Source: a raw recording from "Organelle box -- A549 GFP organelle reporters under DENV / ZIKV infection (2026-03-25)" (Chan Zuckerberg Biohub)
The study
Live A549 human lung adenocarcinoma cells, each well carrying one GFP-tagged organelle marker, were imaged in 3D on a spinning-disk confocal under four conditions: two uninfected wells, one Dengue-infected and one Zika-infected. The collection allows organelles and cell shape to be compared between conditions.

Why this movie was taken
It is one of 9 fields from the Dengue well (C2) with the chromatin marker; nobody chose it for what it shows. Left: GFP-tagged H2BC21 (a histone, marking chromatin), maximum projection that may not span the cells' whole depth, gamma 0.7, fixed contrast; the brightest parts can saturate. Right: label-free phase of the same field, one plane, reconstructed from brightfield. No channel reports which cells are infected. There are 4 frames, at 0, 6, 12 and 18 h after the first; filming began a few hours after virus was added, dose not given. Scale 0.353 µm per pixel. Cells can move, divide or detach unseen between frames. Bleaching, drift and focus are uncorrected. Fields of one well may overlap and are not independent replicates.

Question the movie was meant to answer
In a well given Dengue virus, what happens, if anything, to the number, shape and brightness of nuclei and to the cells' appearance in phase over 18 h, and does it differ from uninfected wells?

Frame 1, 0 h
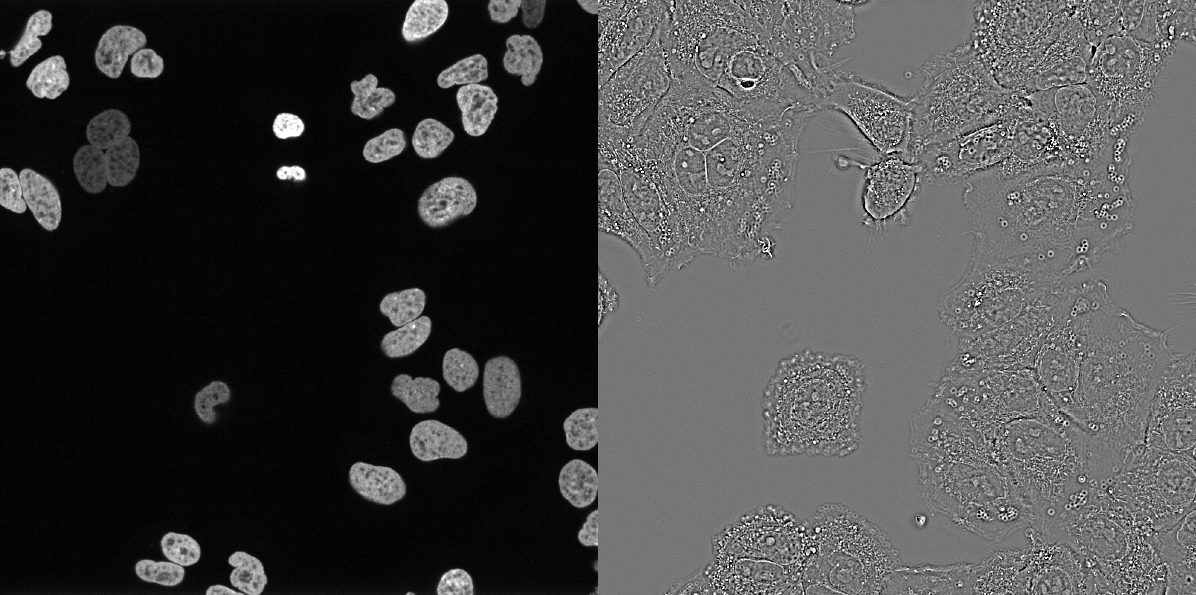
These are A549 lung adenocarcinoma cells, an epithelial line that spreads as flat islands and divides roughly once a day. GFP-tagged H2BC21 is built into nucleosomes, so its signal maps chromatin: dark holes inside nuclei are mostly nucleoli, and compaction raises brightness. Phase adds cell borders, granules and droplets. Dengue is an RNA virus known to replicate on ER membranes in the cytoplasm, so any nuclear change would probably be indirect, through stress, altered division or death. The series asks whether such changes appear, without showing which cells are infected.

A few hours after virus addition, most cells look intact: they lie spread in islands around open substrate, and their nuclei hold textured interphase chromatin. Two neighbouring cells at the gap differ, with small, intensely bright nuclei, the lower one bilobed, in compact bodies with thin attachments. They could be recently divided sisters still decondensing, or cells condensing chromatin before death; one frame cannot decide. Several nuclei are lobed, and three dim ones press together, probably within one multinucleate cell. Aneuploid A549 cultures contain such forms without infection, and the dimness may simply reflect lower reporter expression. One isolated cell, granular with a blebbed-looking margin, has a dim, kidney-shaped nucleus. None of this can yet be assigned to Dengue.

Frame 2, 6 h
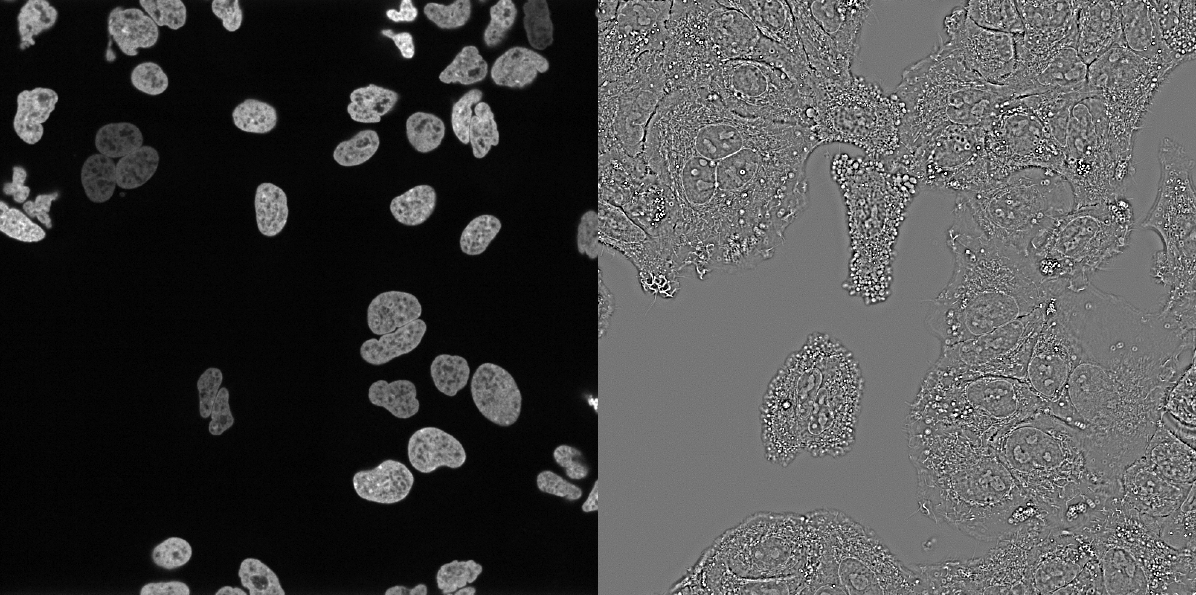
The two gap cells have probably come out of mitosis as sisters. Their compact nuclei, about 100 and 65 µm² at 0 h, are now textured ovals of about 170 and 200 µm², and both bodies have spread, so condensation before death no longer fits. As chromatin decondenses and the nucleus swells, the same histone spreads over a larger volume, which accounts for the dimming.

The culture is probably still cycling elsewhere. Where one large nucleus lay beside the gap, two smaller ones now sit apart, consistent with an unseen division. At the upper edge, two compact, bright, irregular nuclei lie where one large bright nucleus was at 0 h, so they are more likely its early G1 daughters than dying cells. At the far side of the large island, a rounded cell with a dense chromatin mass, cut by the frame, is probably in mitosis.

The isolated cell survives and has spread slightly. Its kidney-shaped nucleus is now two apposed profiles, from division, from deeper lobing, or because part of it lay outside the imaged depth before.

The trinucleate reading holds. Beside that cell, two small lobulated nuclei now accompany a smooth one where two smooth ones lay, either daughters or arrivals; another nearby nucleus carries a chromatin bud on a strand. Without widespread shrinkage or loss, no Dengue effect is evident.

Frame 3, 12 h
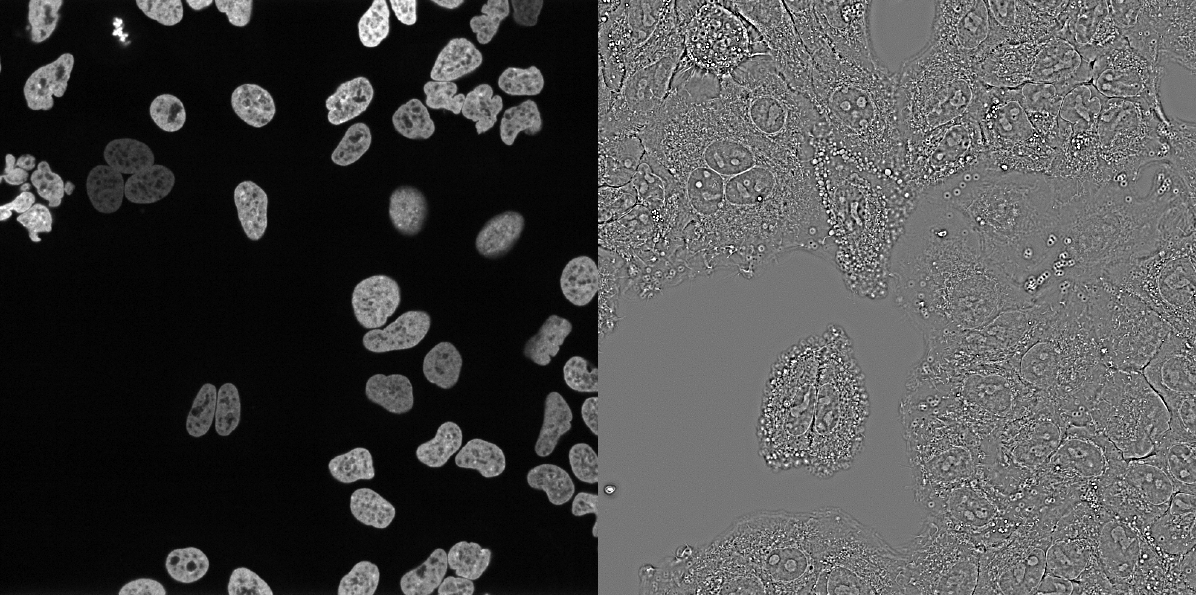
The culture is still proliferating 12 h into the movie. At the upper edge, one cell has probably entered mitosis: its chromatin is packed into a small, saturated, irregular mass, and its body is rounded but tethered by spiky retraction fibres, which favours mitosis over apoptosis. It sits where a nucleus carried a bud on a strand at 6 h, so that cell may be the one dividing, though the match is uncertain. About 100 µm away, across the notch between islands, the compact pair of 6 h appears to have become smooth, larger interphase nuclei, still among the brightest, supporting the early G1 reading over death.

Lower in the island, four smaller nuclei occupy the place of two large ones, so both cells probably divided unseen. In the isolated cell, the two nuclei are now clearly separate ovals with a seam between them in phase, favouring two sister cells over one lobed nucleus.

Cells have also spread into the gap. The three dim nuclei persist together, and beside them most nuclei are now lobulated, perhaps from faulty mitoses; the uninfected wells also contain lobulated nuclei. Nothing yet points to Dengue blocking division or killing cells widely.

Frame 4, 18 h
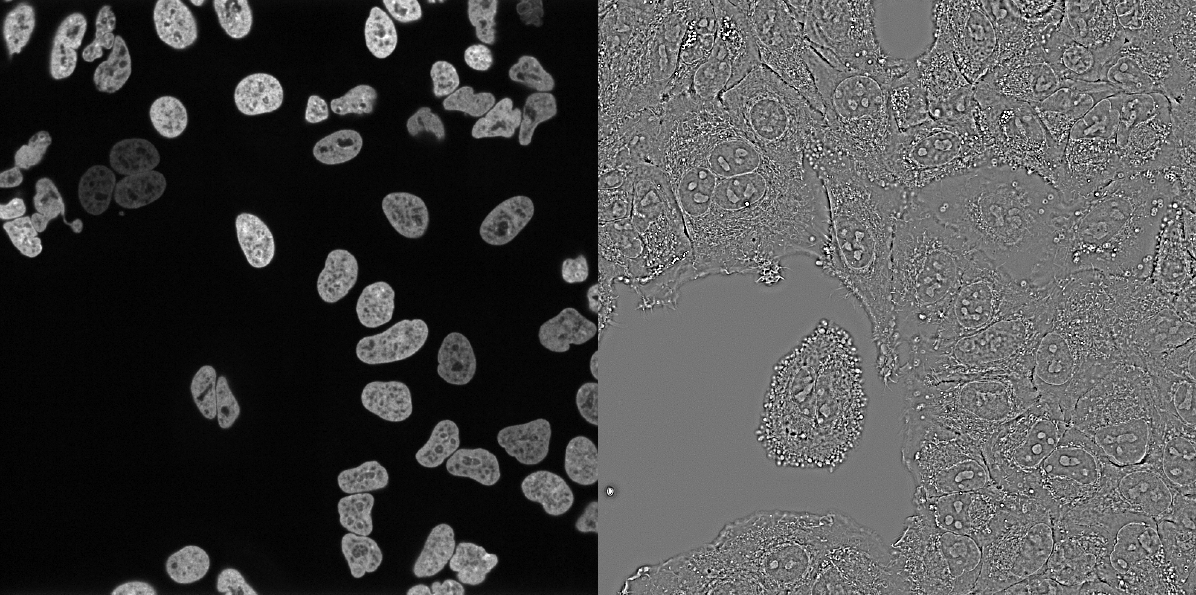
The mitotic cell at the upper edge has probably left mitosis: its saturated chromatin mass and rounded body are gone. Two nuclei not there at 12 h now occupy its site, one bean-shaped and one broken into several joined lobes. If they are its daughters, that division was probably faulty, although moving neighbours could have supplied them.

Division continues elsewhere. Deeper in the island, two smaller nuclei replace one large one, a few small, bright, compact nuclei suggest other recent divisions, and the edge cells keep spreading into the gap.

Beside the trinucleate cell, one lobulated nucleus has a small chromatin bud at the end of a thin strand, where a bud lay close by at 12 h. This is probably an extruded lobe or tethered micronucleus, perhaps left by faulty segregation. Other nuclei nearby carried such buds at 0 and 6 h, and uninfected wells show them too.

In the isolated cell, the seam is no longer clear and one outline encloses both nuclei, so my two-sister reading is weakened; it may be binucleate. The trinucleate cell persists, but its chromatin signal has dimmed since 12 h.

Without widespread condensation or detachment, no Dengue effect is evident by 18 h; infection remains unmarked.

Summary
H2BC21-GFP sits in nucleosomes, so it follows chromatin through compaction at mitosis and decondensation in G1. These A549 cells kept cycling, spreading and closing the open substrate throughout.

At 0 h, two compact, bright nuclei lay in small bodies at the gap. By 6 h they were ordinary textured ovals in spread cells, so these were probably recently divided sisters re-entering interphase. A second compact pair at the upper edge at 6 h replaced one large nucleus and appeared to follow the same course by 12 h. A rounded cell cut by the frame at 6 h and another with retraction fibres at 12 h were probably in mitosis; by 18 h two interphase nuclei, one multilobed, occupied the second one's site. Elsewhere, smaller paired nuclei replaced larger ones, implying divisions missed by the 6 h interval.

A trinucleate cell persisted. The isolated cell went from one kidney-shaped nucleus at 0 h to two apposed profiles at 6 h and clearly separate ovals by 12 h. Lobed nuclei and tethered chromatin buds were present from 0 h, and lobulated nuclei became common beside the trinucleate cell from 6 h.

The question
The movie answers this partly. Nuclei in view rose from about 40 at 0 h to about 60 at 18 h, roughly 1.6-fold, through division and possibly cells moving in. By the same approximate count, a second Dengue field rose about 1.9-fold and three uninfected fields 1.7- to 1.9-fold. Median area of whole nuclei stayed near 180 to 200 µm², and median brightness fell only about 10% on the display scale. At 18 h the median was about 155 to 170 µm² in the uninfected fields and 165 µm² in the second Dengue field, so the larger nuclei here are not a consistent Dengue feature. The most condensed chromatin is best explained by mitosis or early G1. Lobulated nuclei, tethered buds and rounded mitotic cells also occur in the uninfected fields. In phase, cells spread and the islands grew denser, without widespread rounding or detachment. No clear difference emerges, but infection is unmarked, fields of one well are not independent, and subtle effects or a low infected fraction remain possible.

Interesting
1. Beside the trinucleate cell, two smooth nuclei at 0 h gave way to two small lobulated ones and one smooth one at 6 h, and to mostly lobulated ones by 12 h; one carried a bud on a strand at 18 h. Faulty segregation, a weakened envelope or incoming cells could explain this. Similar forms in uninfected fields show that Dengue is not required. Imaging every few minutes with lamin and centromere markers, then staining for viral protein, would test it.

2. The trinucleate cell showed no division in any frame. Its nuclei enlarged by about 10% while their summed chromatin signal fell by about a third, whereas the isolated cell's signal nearly tripled, so brightness changed cell by cell. Falling reporter supply, bleaching or depth could dim it; depth, DNA replication or reporter expression could raise the other. In RPE1 cells, multinucleation after a mitotic error blocks proliferation (PMC8035210), so arrest is plausible but a guess. EdU, p21 staining and DNA content would test it.

3. The isolated cell kept a margin packed with refractile granules, droplets or blebs, and the gap sisters showed similar margins at 6 h but less after joining neighbours by 18 h. Two small isolated groups or cells in uninfected fields lacked such a dense rim, too few to conclude from. Sparse contact or recent division could explain it. Dengue increased lipid droplets in BHK cells (PMC2760139) but reduced droplet volume in hepatocytes (PMC3185800), so even the expected direction is unclear. Confidence is low; lipid dye with NS3 staining, at matched density with and without virus, would separate these.

